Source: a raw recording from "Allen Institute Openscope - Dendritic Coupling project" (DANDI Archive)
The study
The project uses two-photon calcium imaging in awake, head-fixed mice, free to run on a wheel, to ask whether coupling between apical dendrites and cell bodies of pyramidal neurons depends on how well visual input matches predictions. Mice were habituated to Gabor-patch sequences and natural movies, whose patterns were violated in later sessions.

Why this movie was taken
It is one of many recordings, not chosen for what it shows; here the movies play only in their habitual forward direction. Male mouse 644972 (Rbp4-Cre;Camk2a-tTA;Ai93, 156 days old), primary visual cortex; GCaMP6f in layer 5 pyramidal neurons brightens when calcium rises with activity. Two planes were recorded simultaneously at 9.5 Hz: left, nominal depth 17 µm, aimed at apical dendrites; right, 285 µm, aimed at cell bodies. A bright cell can ghost at the same spot in the other panel (crosstalk). The clip is a 50.12 s excerpt, 160 frames, each averaging 3 raw frames (about 0.3 s). Movies: 'worms' 0.8-9.8 s, 'Touch of Evil' 10.8-19.8 s, 'flower' 20.8-29.8 s, 'worms' 30.8-39.8 s, 'flower' 40.8-49.8 s, with 1 s blanks between. Recorded running speed is 0 throughout. Motion-corrected and denoised by the authors; fixed contrast set separately per panel, gamma 0.7; panels shrunk; scale not recorded.

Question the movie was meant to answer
Does calcium activity in the dendritic and cell-body planes change during familiar movies and blanks, and is it related between planes?

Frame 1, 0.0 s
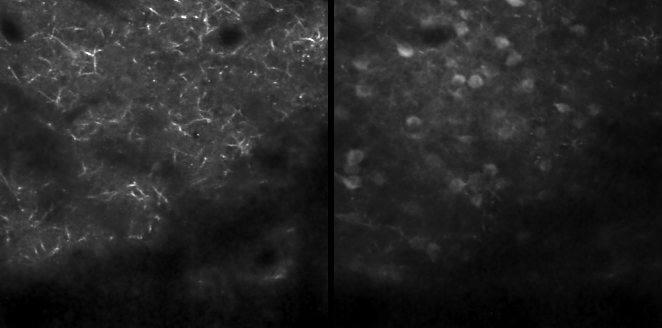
Layer 5 pyramidal neurons span this cortex from deep cell bodies to apical tufts that branch just beneath the surface, so the two planes sample opposite ends of the same cell class. In the superficial plane, GCaMP6f fills thin, branching tuft segments. In the deeper plane it fills rounded somata, several with darker centres, as expected because the sensor is largely excluded from the nucleus. The unlabelled dark ovals are probably blood vessels, and the fading toward one side probably marks tissue that is shaded or out of the plane.

In pyramidal neurons generally, basal and perisomatic inputs drive spiking, while tufts collect feedback from higher areas. Back-propagating spikes and dendritic calcium spikes can link the two compartments, though inhibition and dendritic filtering can separate them. The experiment asks whether familiar movies and blanks change calcium at either end, and whether the two ends change together. No trunk can be followed between planes, so soma and tuft cannot be matched cell by cell here.

The mouse is stationary and the screen is still blank, just before 'worms'. A minority of somata and scattered tuft branches stand out from a dim neuropil, which suggests sparse activity, but one frame cannot separate raised calcium from stronger expression or better focus.

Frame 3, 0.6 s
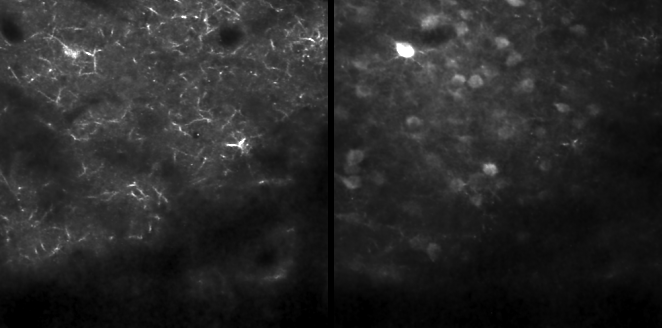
A few layer 5 neurons become active during the blank, probably from ongoing cortical drive, since the first rises precede the movie. One soma beside the vessel brightens slightly at 0.3 s, then surges by 0.6 s, when short proximal dendrites also stand out around it. That probably reflects a burst of spikes admitting calcium through voltage-gated channels. A second soma brightens more modestly and another appears beside the vessel, while most neighbours stay unchanged, so this is sparse firing. If the last frame's averaging runs past 0.8 s, an early visual contribution to its final surge cannot be excluded.

In the superficial plane, one cluster of tuft branches brightens by 0.3 s and further by 0.6 s, consistent with a local dendritic event or back-propagating spikes. The rounded patch matching the brightest soma's position is probably crosstalk, as is the faint branched copy of the tuft in the deep plane. Near-coincidence alone does not show that the active tuft and somata belong to the same neurons.

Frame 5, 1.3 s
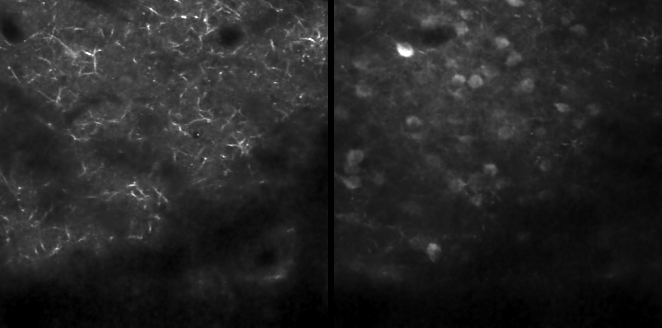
The blank-period events are ending as pumps and exchangers clear calcium, while a different soma becomes active around the start of 'worms'. The active tuft cluster dims by 0.9 s and is close to its starting level by 1.3 s. The second soma also falls back. The brightest soma declines more slowly, while most of its fine proximal dendrites fade; thin processes generally clear calcium quickly because they have much membrane for little volume. The soma probably took on a larger load or fired a few more spikes, and display saturation may hide part of its early decline.

A previously dim soma, far from the vessel, brightens by 0.9 s and stays bright at 1.3 s. The timing fits a response to movie onset, but one rise could equally be spontaneous. Most other somata and tuft branches barely change, so no population-wide onset response is visible.

The superficial patch fades with the brightest soma, and the deep branched copy fades with the tuft, supporting the crosstalk reading.

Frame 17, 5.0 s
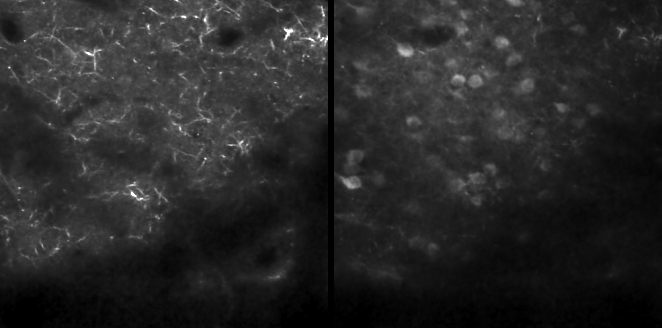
Layer 5 activity subsides through the first seconds of 'worms', then a soma and a few tufts become active in quick succession about 4 s into it. The soma that rose near movie onset dims sharply by 1.9 s and is close to its starting level by 2.5 s, so its response was transient. The brightest soma drops quickly, then levels off, perhaps because it keeps firing at a low rate or has strong resting fluorescence.

The quiet is broken by two small events: one tuft cluster flickers at 2.5–2.8 s with no clear soma, and a single soma rises at 3.8–4.1 s with no clear tuft. A pear-shaped soma at the edge of the deep plane then surges at 4.7 s. It is already fading at 5.0 s, when one compact tuft cluster brightens intensely and the cluster from 2.8 s flares again. Such rapid filling of several branches fits a dendritic calcium spike or back-propagating burst, while neighbouring tufts stay quiet. The strongest cluster's branched match in the deep plane is probably crosstalk.

Because the soma leads by about 0.3 s, far longer than a spike takes to reach the tuft, one event within a single cell is unlikely; shared input is possible. One presentation cannot separate a response to movie content from spontaneous activity.

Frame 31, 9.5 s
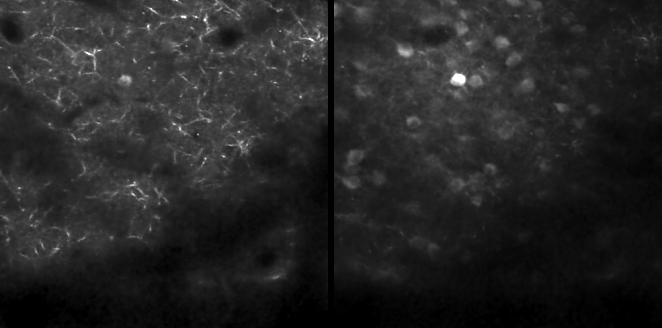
Layer 5 activity shifts from brief, local events to prolonged firing in one soma late in 'worms'. The strongest tuft cluster peaks at 5.4 s and the pear-shaped soma keeps fading, while a different tuft branch beside a superficial vessel flares at 5.4–5.7 s and is near baseline by 6.6 s. At least four deep somata brighten modestly at the same time. Another, longer dendrite lights along its length at 6.9 s and is mostly dim by 7.6 s. The matching deep processes are probably crosstalk.

One soma of a close pair surges at 7.3 s and remains intense through 9.5 s, while its neighbour barely changes. GCaMP6f normally decays faster than this, so the cell probably keeps spiking; its unsaturated superficial ghost dips at 8.8 s and recovers, hinting at renewed bursts. A soma near the deep vessel peaks at 7.6 s, then fades.

A thin superficial dendrite beside the other surface vessel, far to one side of the paired soma, lights at 7.3 s and peaks again at 8.2 s, and two small superficial spots flash at 7.3 s. They share the start of the soma's plateau more than its later part. They could belong to that cell or to another driven by the same input, and movie drive remains unproven.

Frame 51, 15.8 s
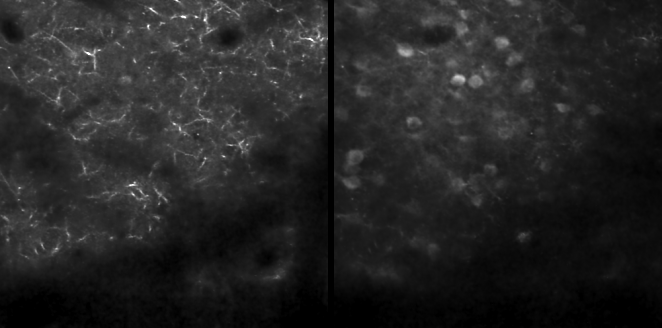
A few layer 5 somata fire in turn across the blank and the first seconds of 'Touch of Evil', and the long-active cell finally quiets. That soma dims through the blank to a low at 11.0 s, then surges again by 11.7 s and peaks at 12.6 s, with its unsaturated superficial ghost following. This supports the earlier idea of repeated bursts rather than one slowly decaying load. It falls sharply by 13.6 s and keeps dimming to 15.8 s, probably as spiking stops and calcium is cleared.

Another soma surges during the blank, at 10.1–10.4 s, and is already fading at 11.7 s, so its rise cannot be a response to the new movie's onset. Its immediate neighbour brightens at 12.6 s and subsides by 13.6 s. By 15.4 s an isolated soma appears in the dim deep region.

The thin superficial dendrite that lit with the paired soma at 7.3 s flares again at 11.7 s, together with that soma's second surge, but is back near its earlier level by 12.0 s and does not follow the 12.6 s peak. If the two belong to one cell, the tuft joins only some of its bursts. Two short tuft segments also flicker at 15.1–15.4 s, with no clear soma.

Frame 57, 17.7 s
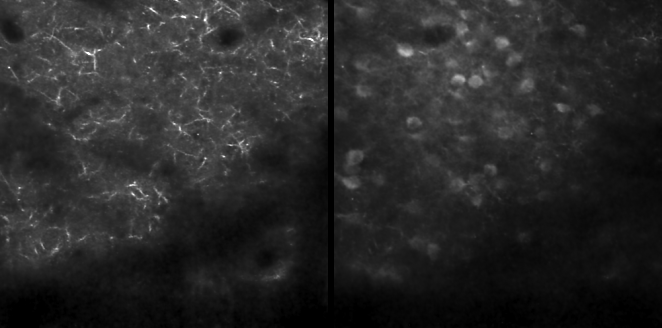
Layer 5 goes quiet in the middle of 'Touch of Evil', with calcium clearing from the last active cells and no clear new burst replacing them. The isolated soma seen at 15.8 s is already much dimmer at 16.1 s and nearly back into the background by 16.7 s. Such a short transient fits a few spikes, since GCaMP6f reports small calcium loads with rapid decay. The long-active soma loses its remaining excess more slowly, then levels off close to the brightness of its immediate neighbour. That steady level probably reflects resting fluorescence, though low-rate firing cannot be excluded.

The visible tuft branches keep nearly the same pattern throughout, so neither end of the pathway shows a strong event although the movie is still playing. Familiar visual input alone therefore does not keep calcium visibly raised in most of these neurons. Shared quiet is not evidence of coupling, because sparse activity would often leave both planes silent together by chance.

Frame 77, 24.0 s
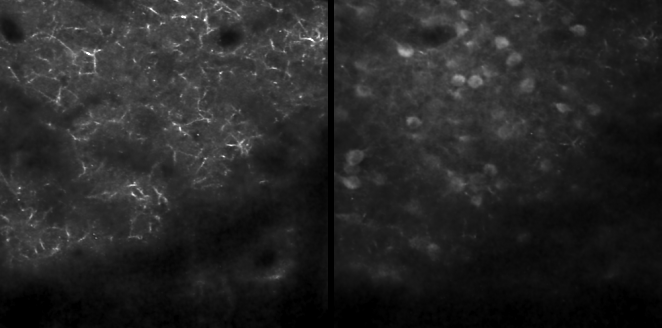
Layer 5 activity re-emerges late in 'Touch of Evil' and then more strongly as 'flower' begins, before subsiding. One soma far from the vessel fires at 18.0 s, in the middle of the first movie, and has mostly recovered by 18.9 s. At 19.9 s, as that movie ends, a small soma beside the deep vessel brightens and a short tuft branch flares; the tuft is back at baseline by 20.5 s.

At 20.8 s, the frame at 'flower' onset, the same distant soma surges again, peaking at 21.1 s, and a star-shaped tuft rises with it from baseline. A second tuft branch lights at 21.4 s and another soma brightens briefly at 21.1 s. A soma at the plane's edge had begun rising at 20.5 s, still in the blank. By 21.8 s the star-shaped tuft and edge soma have fallen back, whereas the surging soma declines gradually and is near its starting level by 24.0 s, as expected if calcium is cleared after a larger burst. Two further tuft segments flicker at 23.3 s.

The soma and tuft start together so close to onset that a visual response is plausible. However, both had fired earlier without this movie, and most cells stay unchanged, so coupling, shared drive and chance all remain possible.

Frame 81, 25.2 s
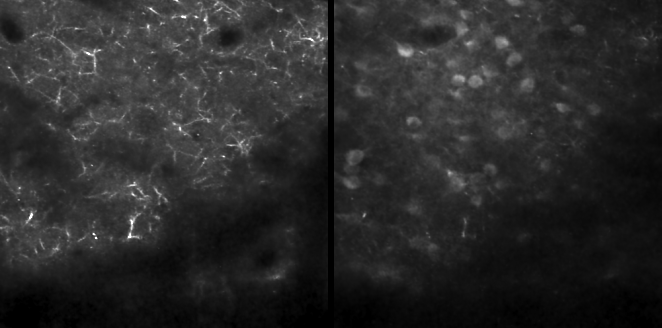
Layer 5 tufts become active in two small groups about 4 s into 'flower', while the somata show no comparable surge. One short segment flares at 24.3 s, together with a branch at a distant site and, more weakly, the star-shaped tuft; the short segment is nearly back to baseline by 25.2 s. A nearby L-shaped branch and a pair of spots beside it then start to rise at 24.9 s. The branch surges along its length by 25.2 s, when a more distant short segment also lights up.

Such brief calcium rises could be local dendritic spikes driven by clustered input, or back-propagating spikes reaching only the stretch in focus. In other mouse V1 recordings only about 3% of layer 5 tuft transients stayed within one branch (PMC6974354), so neighbouring branches that peak about a second apart probably belong to different cells.

In the deep plane, the thin processes matching the L-shaped branch and distant segment are probably crosstalk. One soma-region patch brightens slightly, but most somata hold steady or dim. Tufts here are thus active without a clear somatic surge in view. Since nearly all tuft events in that earlier work also appeared at the soma, their own somata probably lie outside the plane.

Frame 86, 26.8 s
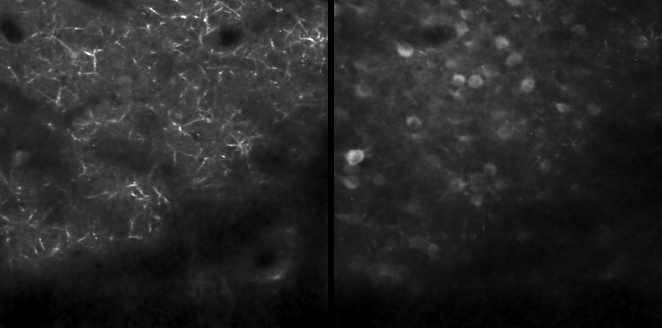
Activity passes from the tufts to a few layer 5 somata about 5 to 6 s into 'flower'. The L-shaped branch and the distant segment stay bright through 25.5 s, then dim together by 25.8 s and approach baseline by 26.2 s, as their calcium is cleared. One soma surges at 25.8 s and is mostly back by 26.8 s, and another at the corner of the plane rises with it. A diffuse patch at the far edge of the deep plane peaks at 26.2 s, when a short deep process glows faintly, and a further soma, after a slight rise, surges at 26.5 s. That last cell's short proximal dendrites stand out too, suggesting a spike burst that also invades them; its rounded superficial match is probably crosstalk.

The tuft-to-soma order is tempting, but dendritic spikes reach the soma within milliseconds, so gaps of several tenths of a second to over a second argue against one event travelling down a cell. More likely, different neurons fired in turn. The second 'flower' can test whether this timing repeats.

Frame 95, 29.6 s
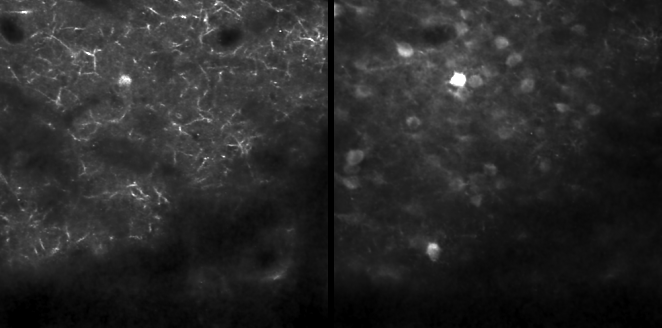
Layer 5 activity lapses for about two seconds, then restarts in a few separate cells as 'flower' ends. The soma that surged at 26.5 s loses most of its excess by 27.7 s, as expected once spiking stops and calcium is cleared. Both planes then stay mostly quiet until 29.0 s, when a soma at the corner of the deep plane and a diffuse branched process brighten; the corner soma has lost almost half of its excess by 29.6 s.

From 29.3 s one soma of the close pair surges, becoming intense at 29.6 s while its neighbour stays unchanged. It is probably the cell active late in 'worms', so its firing does not seem tied to one movie's content. A distant soma, already rising slightly at 29.0 s, also surges.

The thin superficial dendrite that lit with the paired soma at 7.3 and 11.7 s flares with it again, at 29.3–29.6 s. It lies far from the site above that soma, so it is not crosstalk from it, and a third coincidence makes a shared cell or shared input more likely than chance. The rounded superficial patch is probably the paired soma's crosstalk. These rises begin before the blank, so movie offset is an unlikely trigger.

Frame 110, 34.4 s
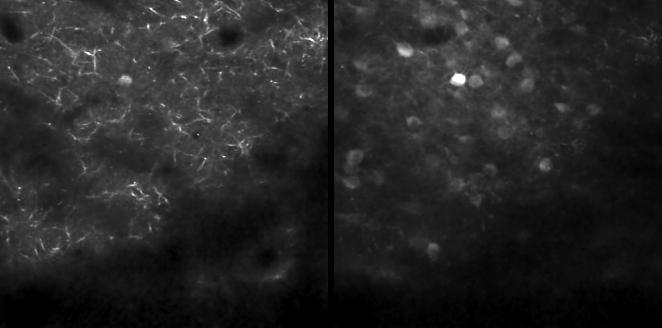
Layer 5 firing continues in one dominant cell across the blank and into the second 'worms', while other somata fire briefly around it. The active soma of the close pair dims through the blank to a low at 31.2 s, rises again from 31.5 s, and is intense from 32.5 to 34.0 s before easing at 34.4 s. Its superficial ghost follows, which again suggests separate bursts rather than one slow decay. In the first 'worms' this cell surged only about 6 s in, so its firing is probably not locked to that movie's content.

The soma that fired in the earlier blank at 10.4 s surges again at 30.6 s, probably before this movie starts, peaks at 30.9 s and has mostly recovered by 31.8 s. Another soma follows at 31.2 s, a delay that could fit a visual response. A diffuse soma then peaks at 33.1 s, one beside the deep vessel at 33.7 s, and another appears at 34.4 s.

The tufts take part as well. A superficial branch flares at 29.9 s, and at 32.5 s the thin dendrite and the two small spots that lit with the paired soma at 7.3 s brighten in the same frame as its new surge; the spots flash again at 34.0 s. Such repeated matching suggests a linked soma and tuft or common input.

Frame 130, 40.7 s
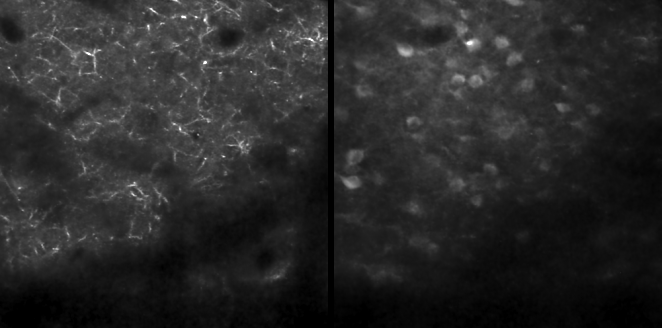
Layer 5 activity winds down through the second half of 'worms', and a few cells restart in the blank that follows. The long-active soma of the close pair is still bright at 35.3 s, drops sharply by 36.6 s and matches its neighbour by 37.5 s, its superficial ghost fading with it. Spiking has probably stopped, letting calcium clear. During the first 'worms' this cell was intensely active at the same point in the movie, so its present quiet is stronger evidence against content-locked firing. A distant soma fires once more, at 35.9 s, and recovers over about a second.

The tuft clusters that surged about 4 s into the first showing stay at baseline throughout the matching stretch, so that event was probably not tied to movie content.

A soma beside the deep vessel glows weakly at 37.5–38.5 s, eases, then climbs from 40.0 s and surges at 40.7 s, while a soma at the plane's edge also brightens. A tiny superficial spot flares from 40.3 s, perhaps a dendrite crossing the plane. These rises begin in the blank, which fits spontaneous activity, although the last frame's averaging may include the first moments of 'flower'; their coincidence does not establish soma–tuft coupling.

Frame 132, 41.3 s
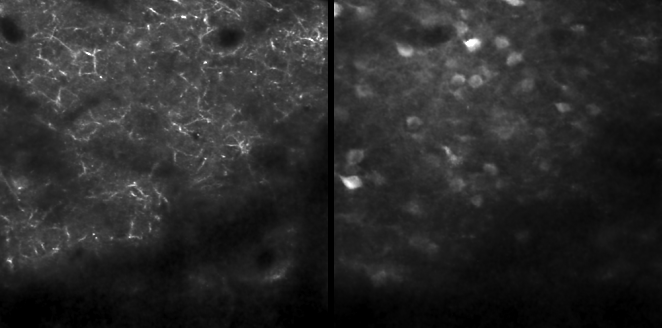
Both planes grow active as the second 'flower' begins, including the most widespread set of tuft events so far. At 41.0 s, about 0.2 s after onset, several thin superficial segments jump from baseline in a single frame: a broken chain beside one surface vessel and others at distant sites. They stay lit at 41.3 s, when the L-shaped branch also brightens weakly. No tuft structure dims as they appear, which argues for calcium rather than tissue movement. The timing fits an onset response reaching tufts of several cells, but the same segments stayed quiet when 'flower' first began, so state or chance may matter.

The soma beside the deep vessel was brightest on one side at 40.7 s, and its whole visible cytoplasm is intense by 41.0 s. The tapering soma at the plane's edge climbs through 41.3 s, which fits continued spiking. Both began rising before onset, so the movie may have prolonged their activity but is not clearly its trigger.

A short, patchy process in the deep plane lights up at 41.0 s and persists at 41.3 s. No matching bright tuft branch lies at that position superficially, so it is probably a real dendrite there. The faint superficial glow matching the edge soma is probably crosstalk, so soma and tuft are co-active here without a demonstrated link.

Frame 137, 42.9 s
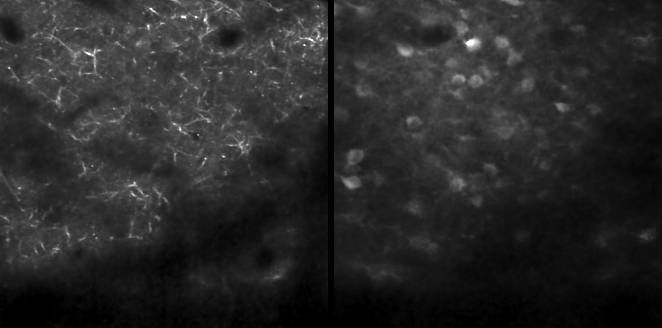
Layer 5 activity keeps changing hands among a few somata in the first two seconds of the second 'flower', while the tufts quiet after their brief event. The short deep process has lost most of its excess by 41.6 s and is barely visible by 41.9 s, consistent with fast calcium clearance from a thin dendrite. As it fades, a soma well away from the deep vessel surges at 41.6 s, about 0.8 s after onset, then declines by 42.6 s. A visual response is possible, but one transient cannot establish it.

The edge soma dims steadily through 42.9 s, as if its spiking has stopped, whereas the soma beside the vessel eases only slightly, probably because it is still firing or cleared less of a larger load. Another soma peaks briefly at 42.6 s, and one in the dim deep region emerges then and strengthens by 42.9 s.

Most of the superficial segments that lit at 41.0 s have lost most of their excess by 41.6 s, and no new strong tuft event replaces them, so the later somatic surges have no clear tuft counterpart in view.

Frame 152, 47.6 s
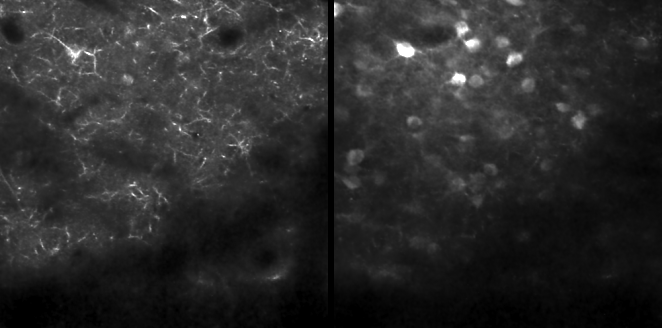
Events from the first 'flower' recur at the same point of the second, and then several layer 5 neurons become active together about 7 s in. The L-shaped tuft branch and its neighbouring spots flare at 45.1 s, 4.3 s after onset; they flared 4.4 s after onset before. The soma that surged at 25.8 s does so again at 46.0 s, with the short deep process that glowed faintly then, and the far-edge patch peaks at 46.3 s. The order is the same and the timing agrees within about 0.2 s, so the movie's content probably drives these cells. Other somata, such as one at the plane's edge at 44.1 s, have no such precedent.

At 47.6 s at least six somata are brighter, the broadest somatic co-activation so far, including a newly intense one beside the vessel with its proximal dendrites, the usual member of the close pair, and the slowly declining cell, which rises again. The neuropil around them brightens too, while the paired neighbour stays nearly steady, so a subset was probably recruited by shared input. The mouse is stationary, so running is not the cause; arousal could be.

The paired soma's thin superficial dendrite flares with it once more. Directly above the most intense soma, a superficial trunk-like branch also brightens. Its patch is partly crosstalk, but its long process was already visible at rest and is probably a real dendrite.

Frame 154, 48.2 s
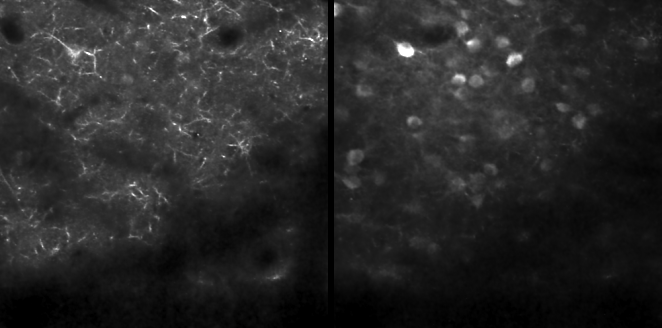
The shared burst of layer 5 activity breaks up within about half a second, and the recruited neurons leave it at different rates. The active member of the close pair and the somata at the near end of the deep vessel already dim by 47.9 s and fall further by 48.2 s, and a more distant soma fades too, probably because their spiking has stopped and calcium is being cleared. One soma away from the vessel instead brightens at 47.9 s before easing, so it probably fired slightly longer.

The most intense soma still looks near its peak, and its proximal dendrites thin only by 48.2 s. The superficial branch directly above it brightens further at 47.9 s along its whole process, then fades by 48.2 s. That process reaches its peak as its faint deep counterpart is already fading, and it stayed dark when the same soma surged at 0.6 s, so crosstalk alone does not explain it. Its position makes it a candidate apical branch of that soma, engaged by this burst but not visibly by the first; no trunk is traced, so this is a guess.

'Flower' is still playing, so movie offset cannot explain the decline. This fits a brief shared input rather than sustained drive, and most other tufts stay quiet.

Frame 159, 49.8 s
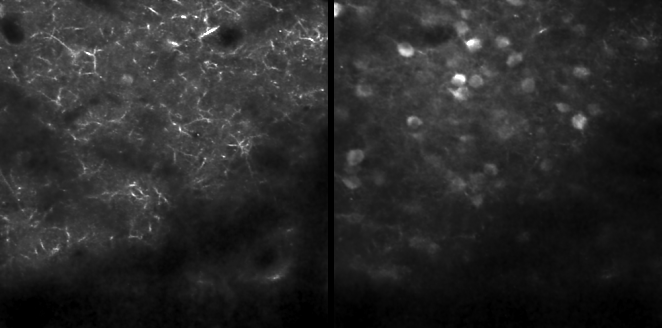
Layer 5 activity regroups in a new set of cells at the end of 'flower', as calcium clears from the previous burst. The most intense soma beside the deep vessel keeps dimming, while the active member of the close pair climbs from 49.2 s to a peak at 49.5 s and the cell touching it follows, strongest at 49.8 s; its immediate neighbour stays nearly unchanged. A corner soma surges from 49.5 s, and by 49.8 s a distant soma surges and another brightens modestly.

A tuft dendrite beside a superficial vessel flares only at 49.8 s, with shorter segments nearby, which fits a dendritic spike or back-propagating burst. Its deep streak and the paired soma's superficial patch are probably crosstalk. The thin dendrite that accompanied the paired soma's larger surges stays dark this time, as expected if a weaker burst fails to invade the tuft.

The paired soma, the cell touching it and the corner soma were also active at this point in the first 'flower', so movie drive is more plausible than I suggested. The distant soma and the bright tuft dendrite, however, are different ones this time. Two showings cannot prove movie drive, especially since the paired soma fired in other movies. The final tuft event may fall at movie offset, and soma–tuft coupling remains undemonstrated.

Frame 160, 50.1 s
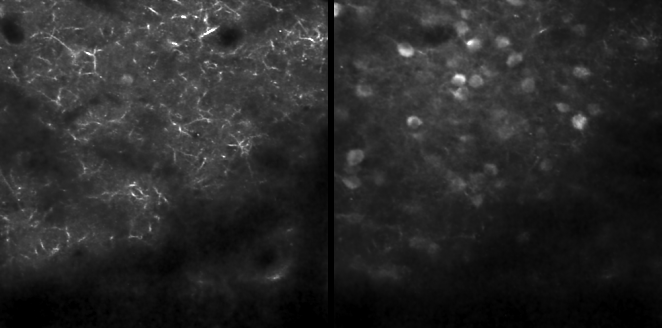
Layer 5 calcium is already falling as the screen goes blank, because the cells that restarted at the end of 'flower' have probably stopped or slowed their spiking. The active member of the close pair and the cell touching it both dim within about 0.3 s, and a soma beside the deep vessel loses more of its earlier load. The distant soma stays bright, as expected if it fired more recently or is still firing, and no new soma visibly surges at offset. The tuft dendrite that flared at 49.8 s begins to dim too, its deep streak fading with it, though most of its excess remains.

Over the whole clip, calcium changes in both planes during movies and blanks alike, in small, shifting sets of cells. A few cells and one tuft branch fired at the same point of both 'flower' showings, which suggests movie drive, whereas 'worms' showed no such repeat. One thin tuft dendrite lit at five separate surges of the same paired soma, the best hint of linked planes, yet that soma also fired without it. With no trunk to match them and two showings of each repeated movie, neither coupling nor movie drive is proven.

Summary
Layer 5 pyramidal neurons have deep cell bodies and superficial apical tufts. Spikes and dendritic calcium events raise calcium, which pumps and exchangers then clear. Here, small, shifting sets of neurons were active against a mostly steady background. Somata and tufts brightened during the opening blank (0.3–0.6 s). About 4 s into 'worms', an edge soma (4.7 s) and then two tuft clusters (5.0 s) rose. One soma of a close pair stayed active for seconds (7.3–9.5 s), surged again at 11.7–12.6 s, and had mostly quieted by 15.8 s, leaving a lull until 17.7 s. A distant soma and a tuft rose as the first 'flower' began (20.8–21.1 s); tuft branches flared (24.3–25.2 s) before a few somata did (25.8–26.5 s). The paired soma was active again from 29.3 to about 36 s. As the second 'flower' began, several tuft segments lit together (41.0–41.3 s). A tuft branch and some somata then repeated their earlier timing (45.1–46.3 s), at least six somata brightened together (47.6 s), and another set rose near the end (49.2–49.8 s).

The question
The movie answers this partly. Calcium clearly changes in both planes, during movies and blanks alike. No response recurs across the plane at every onset or offset. However, one tuft branch (25.2, 45.1 s), one soma (25.8, 46.0 s) and a far-edge patch (26.2, 46.3 s) fired at matching times in both 'flower' showings. About six recording sites matched at this interval, and at most two at any unrelated one, so part of the activity is probably driven by that movie. 'Worms' gave no such repeat. In other mouse V1 work, natural-movie responses are likewise sparse episodes fixed in time (PMC8397750).

For the relation between planes, one thin superficial dendrite lit with five surges of the paired soma (7.3, 11.7, 29.6, 32.5, 47.6 s), far from its crosstalk position. A branch directly above another soma lit with that soma at 47.6–47.9 s but not at 0.6 s. These suggest linked, though not obligatory, activity. Elsewhere tufts flare without a clear somatic surge in view (24.3–25.2 s) and somata surge without a tuft (12.6, 41.6 s). In single layer 5 cells elsewhere, almost all tuft events reach the soma while about 40% of somatic events fade before the tuft (PMC6974354). No trunk is traced here, so shared input remains possible.

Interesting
The paired soma repeatedly sustains calcium for seconds while its immediate neighbour barely changes (7.3–9.5, 32.5–34.4 s), and the same thin tuft dendrite joins its larger surges but not the smaller one at 49.5 s. They may be one cell whose weaker bursts fail to invade the tuft, or two cells sharing input. I am confident of the coincidence, not its cause; a depth stack tracing the dendrite to its soma would decide.

During both 'flower' showings the same order recurs: L-shaped tuft branch, then soma, then far-edge patch, within about 0.2 s. These are probably different cells following the scene. Confidence is moderate with two showings; many randomized repeats, with that scene moved or removed, would test it.

Tuft segments at distant sites lit within one frame of the second 'flower' onset (41.0 s) but not the first. Feedback at onset could depend on brain state. I am sure of the event, unsure of its trigger; pupil recording and repeated onsets could separate these.

